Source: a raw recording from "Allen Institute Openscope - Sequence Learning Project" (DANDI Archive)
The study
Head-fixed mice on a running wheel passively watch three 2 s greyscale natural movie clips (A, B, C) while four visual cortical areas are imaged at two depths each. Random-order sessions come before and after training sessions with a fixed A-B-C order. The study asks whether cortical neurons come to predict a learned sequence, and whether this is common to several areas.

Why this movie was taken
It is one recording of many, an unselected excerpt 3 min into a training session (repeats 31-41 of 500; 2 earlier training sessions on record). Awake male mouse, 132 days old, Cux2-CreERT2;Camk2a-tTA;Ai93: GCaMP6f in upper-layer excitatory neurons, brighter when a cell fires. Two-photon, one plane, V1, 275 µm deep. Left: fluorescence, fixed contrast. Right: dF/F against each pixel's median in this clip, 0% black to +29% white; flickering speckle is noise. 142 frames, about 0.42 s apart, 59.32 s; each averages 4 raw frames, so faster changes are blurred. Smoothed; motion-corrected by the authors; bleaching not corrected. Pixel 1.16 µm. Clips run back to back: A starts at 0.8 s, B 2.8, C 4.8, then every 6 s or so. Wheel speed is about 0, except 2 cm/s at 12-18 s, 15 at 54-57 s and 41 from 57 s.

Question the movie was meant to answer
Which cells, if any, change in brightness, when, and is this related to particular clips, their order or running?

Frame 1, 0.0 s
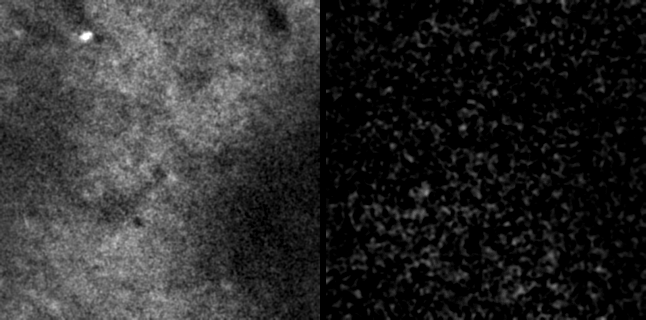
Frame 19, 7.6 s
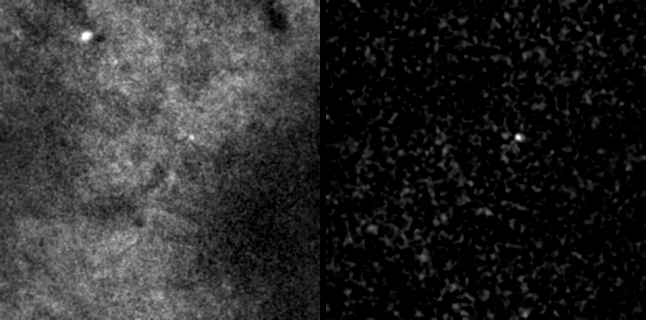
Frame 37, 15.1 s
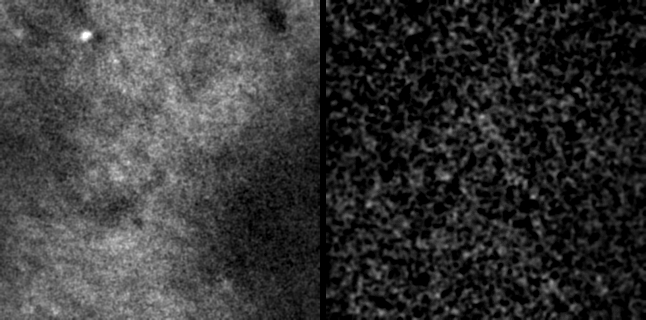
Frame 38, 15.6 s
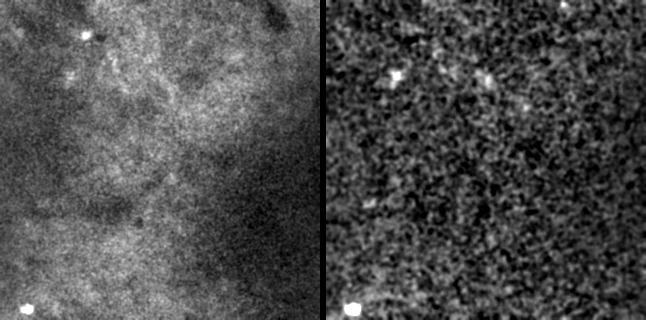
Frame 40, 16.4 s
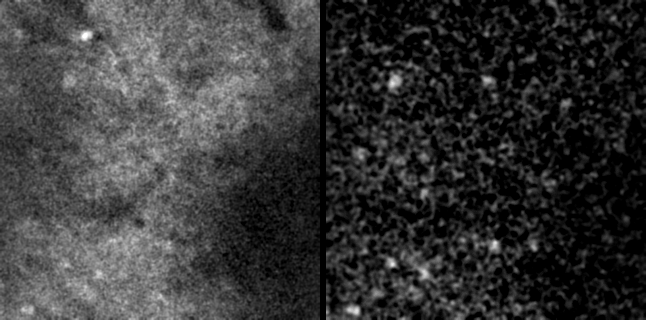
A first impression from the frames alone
Haze changes often split into upper and lower bands, which may reflect scan timing and escape the dim-region control. Seen: speckle density is often uneven from top to bottom: denser low at 0.0, 25.2 and 37.0 s, denser high at 1.7, 32.0 and 51.7 s. At 25.2 s, soon after A onset, a horizontal row of elongated patches lies near the change. Known: a raster scan acquires rows one after another, so a change in screen light within a raw frame affects rows unequally, and averaging four raw frames only dilutes this. Inference: the dim region occupies the lower part of the field, so an upper-half rise from stray light would look like excess tissue signal. Note 16 used that excess at 51.7 s to favour neuropil, and the inference is weaker than it seemed. Retinotopically organised neuropil input is the biological alternative.

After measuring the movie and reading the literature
Upper-lower haze is mostly not a scan artefact
In six hazy frames that are uneven from top to bottom, the unevenness is larger than slowly changing screen light caught row by row should give, and in the largest one it follows the amount of fluorescent tissue; one other frame does look like added light and stays unexplained.

The tests that would settle this, unaveraged frames with line times and a laser-off run, are not possible on this file. One of the six named frames, 32.0 s, also goes against my reading: its ramp is additive (-50±13, fluorescence-weighted 7±10), as a brief flash or display flicker would be.

The clips come back every six seconds, so light from the screen must repeat and must add equally to dark and bright tissue. Background calcium fluorescence must be larger where there is more indicator. A large repeating component does behave like light: it is strongest in the dim region (cycle r 0.75), almost equal in dim and bright pixels (ratio 1.15 against 2.86 for fluorescence), and shared with four of five other movies. That it comes from the screen is inferred.

The unevenness is real in six of six named frames, but imbalance beyond two-fold occurs in 12 of 142 frames, and row-wise structure is no stronger than column-wise. All six exceed what averaging four raw frames would leave of a light step, and predictions from the screen's time course are 1-8 counts against 19-73 seen. That limit is not specific: left-right differences also exceed it in 49 of 142 frames, against 55 top-bottom, and a flash shorter than a frame escapes it.

The stronger evidence is within rows. At 51.7 s brightening rises with local fluorescence in 16 of 16 row bands, 161±30 counts per 1000 in the upper half and 55±6 in the lower, and it persists at 52.2 s in 14 of 16. Light timed to rows would be equal along a row. So for this frame the earlier note's choice of tissue signal over stray light stands without relying on the dim region. Neuropil is my inference: an edge only 7° from the rows, an even fractional change within rows and a poorer match to the reference leave depth change or row-dependent gain at about a quarter.

This cannot be extended to all bands. Of six frames, three have a fluorescence-weighted gradient, one an additive one and two neither. In another V1 movie the top-bottom difference does follow the clips (r 0.66), unlike here (0.14). Pooled by hand, six movies suggest a lag of about 20±5 ms between half-field centres (left-right 6±4), worth at most seven counts; in this movie alone it is not significant, and an effect near 12 counts would be missed in a single frame.

Coherent, distance-graded neuropil fluctuation in V1 (PMC5519560) and stimulus-light contamination (PMC9041195) are known. What remains is one uneven event in one plane.

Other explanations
A. Screen light caught row by row. About 3% for 51.7 s; about 10% as the main cause across the six, mostly because of 32.0 s. AGAINST: averaging four raw frames limits a single step to a quarter of its size; 6 of 6 named frames exceed the limit from adjacent dim pixels (27/9, 21/6, 28/7, 47/3, 28/12, 101/16 counts). A lag of a whole frame predicts 1-8 counts against 19-73 observed. The predicted sign is wrong in 4 of 6, but scan direction is unknown since the picture may be mirrored, so sign is weak evidence. Frames with big light steps or onsets are not more uneven (13.7 vs 15.7; 13.1 vs 16.2). FOR: over the whole clip the limit is exceeded top-bottom in only 55 of 142 frames, and left-right in 49, so it is not a specific detector; 3.4 s lies within it (23 vs 24). Top-bottom difference correlates with the dim-region rate of change, r -0.23, lag 51±18 ms, though left-right gives 31±14. In the other V1 movie the top-bottom difference does follow the clip (r 0.66; LM 0.36; here 0.14). The limit uses averaged frames, so a brief flash or display flicker escapes it.
B. Depth change, row-dependent gain or motion. About 25% for 51.7 s. FOR: fractional change is fairly even within a row (about 11-14% upper, 4-6% lower in fluorescent pixels); correlation to reference drops to 0.81 from 0.88 in the upper half. AGAINST: in-plane shift 0.2 px or less; edge row varies across columns.
C. Clip-driven retinotopic neuropil. About 10% here: gradient hardly repeats (r 0.10-0.14), but r 0.66 in the other V1 movie keeps it open there.
D. Noise. Unlikely for 32.0, 51.7 and 52.2 s; less secure for the weaker four.

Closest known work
PMC5519560 (opened, passages), nearest: neuropil in mouse V1 layer 2/3 fluctuates coherently between trials, declining gently with distance to about 200 µm. SAME: diffuse, non-stimulus-locked, spatially graded background signal. DIFFERS: gratings, OGB/GCaMP6s, averages, no separation from screen light. LEFT AS NEW: only one uneven event in one plane; nothing of general weight.
PMC9041195 (opened, passages): stimulation light interferes with two-photon detection and makes image artefacts; light is synchronised to scan retrace. SAME: stimulus light added to the image. DIFFERS: LED hardware, no movie screen, no row analysis.
PMC4299654 (opened): the passages found do not treat light leak.
PMC10238096, PMC5030095 (openings only): movement- or arousal-linked cortical activity; leads, not tests.

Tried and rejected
Injection controls, 6 quiet frames: a 75-count additive upper band was read as additive (median Z -3.7; fluorescence 0.1), a 7% fluorescence-weighted band as such (-3.4; additive -0.5); a 12-count band was NOT detected. So single frames cannot exclude raster effects of about 12 counts.
Image shifts at most 0.5 px, 0.2 or less at 32.0 and 51.7 s.
Additive gradients, fraction |Z|>3, top-bottom/left-right in six movies: 0.04/0.04, 0.00/0.03, 0.06/0.07, 0.01/0.01, 0.05/0.05, 0.06/0.20.
Step limit as a general detector: rejected, since left-right differences exceed it nearly as often (49 vs 55 of 142).
Within-row test elsewhere: 32.0 s 8 of 16 bands positive, slope about 0, i.e. additive; 0.0 s 9 of 16; 25.2 s 8 of 16 (upper -9±4, lower 29±8); 1.7 s 11 of 16; 37.0 s 0 of 16, a fluorescence-weighted dimming in both halves.
Edge fits at 51.3, 52.2 and 54.7 s failed or were ill-determined.
Processing: 4-frame averaging, smoothing, shrinking and the excerpt's median baseline cannot make within-row dependence on fluorescence in one frame, but the author motion correction could not be undone, and damping of dim pixels in the dF/F panel makes the lower right look emptier there, so raw intensity was used for all tests of cause.

